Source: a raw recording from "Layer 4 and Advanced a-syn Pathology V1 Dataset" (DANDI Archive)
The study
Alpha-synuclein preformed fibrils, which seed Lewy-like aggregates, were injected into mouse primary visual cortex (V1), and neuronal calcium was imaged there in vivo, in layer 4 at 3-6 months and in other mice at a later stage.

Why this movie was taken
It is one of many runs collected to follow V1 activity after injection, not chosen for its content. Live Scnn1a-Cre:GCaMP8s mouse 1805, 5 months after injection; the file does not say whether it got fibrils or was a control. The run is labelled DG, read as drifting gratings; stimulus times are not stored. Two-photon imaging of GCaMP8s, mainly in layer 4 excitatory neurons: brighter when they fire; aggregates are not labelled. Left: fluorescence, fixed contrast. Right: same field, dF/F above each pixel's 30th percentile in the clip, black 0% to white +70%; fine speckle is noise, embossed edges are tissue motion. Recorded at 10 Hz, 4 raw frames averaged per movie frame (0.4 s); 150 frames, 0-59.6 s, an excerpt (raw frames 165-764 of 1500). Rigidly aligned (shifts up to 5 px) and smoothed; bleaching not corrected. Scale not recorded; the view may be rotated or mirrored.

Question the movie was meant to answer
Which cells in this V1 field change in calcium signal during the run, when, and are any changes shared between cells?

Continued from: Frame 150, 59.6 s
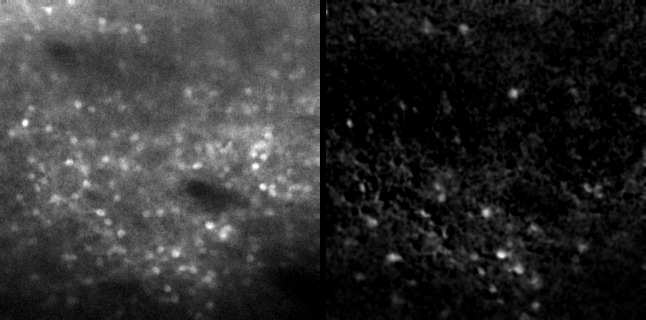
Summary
Layer 4 excitatory neurons in V1 combine thalamic and local cortical input. Spiking admits calcium, which brightens GCaMP8s, and the signal fades as calcium is cleared. Activity was sparse at 0.0 s. The diffuse signal, probably mostly axons and dendrites, then rose and fell repeatedly, by 20-30% at 2.4, 3.6, 5.6, 10.4, 30-31 and 58.4 s and less at other times. It sank 9-17% below baseline at 12.8, 27.2, 37.6, 40.8 and 44.8 s. These rises are not random in time: a 4.0 s rhythm carries about a sixth of the shared variation and a quarter of that in the sparse tissue. Tissue displacement lacks this rhythm.

Each rise recruited only some somata, most of them at 32-35 s, partly during movement. Some neurons flared briefly, others held their signal for seconds, and a few fired when the field was quiet. The largest transient tripled one lower soma's fluorescence at 10.8 s.

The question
Largely, for which cells and when. Scattered somata change on their own schedules: the adjacent pair and two isolated cells at 0.0 s, two lower-edge neurons from 5.2 to about 12 s, a lower neuron near 8, 12, 44, 52 and 56 s, and one cell beyond the bright cluster at 13.2, 27.2 and 54.4 s. Changes are also shared. The diffuse signal rises together across the field, and the number of active somata moderately follows it (r about 0.56), although a typical single cell does not. The vessels rise by the same fraction as the tissue, from out-of-focus neuropil or a whole-field brightness change, so the size of the neural part is uncertain. The 4 s rhythm probably reflects regular grating presentation, but without stimulus times or treatment no change can be assigned to a particular grating or to alpha-synuclein.

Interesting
1. A few neurons keep time with the 4 s rhythm. One of the central pair peaks near multiples of 4 s (0.4, 4.0, 12.4, 16.0, 20.0, 24.0, 32.4 s) and skips some cycles, as a tuned cell would. No measured cell is nearly as regular at other periods, and four of five other runs, three from other mice, share the 4.0 s period in the diffuse signal. I am confident of the rhythm, moderately of its visual origin. Align traces to the stimulus log.

2. Sparse and lower tissue alternate within that rhythm: the sparse tissue leads about halfway through each cycle and the lower tissue near its start (42.0-44.0, 50.4-52.0 s). The difference does not follow displacement, which favours regional input, perhaps across layers or retinotopy, over focus tilt. Confidence is moderate to low. Fast multi-plane imaging with a calcium-independent red label would decide.

3. The bright-cluster somata have high resting fluorescence yet usually small dF/F, though some flare (30.4, 39.2 s). Strong expression, raised calcium or steady firing, which lifts the baseline, could explain it. The pattern is fairly secure, its cause unknown. Test with lifetime calcium imaging, targeted recordings, and phospho-synuclein staining in fibril-injected and control mice.

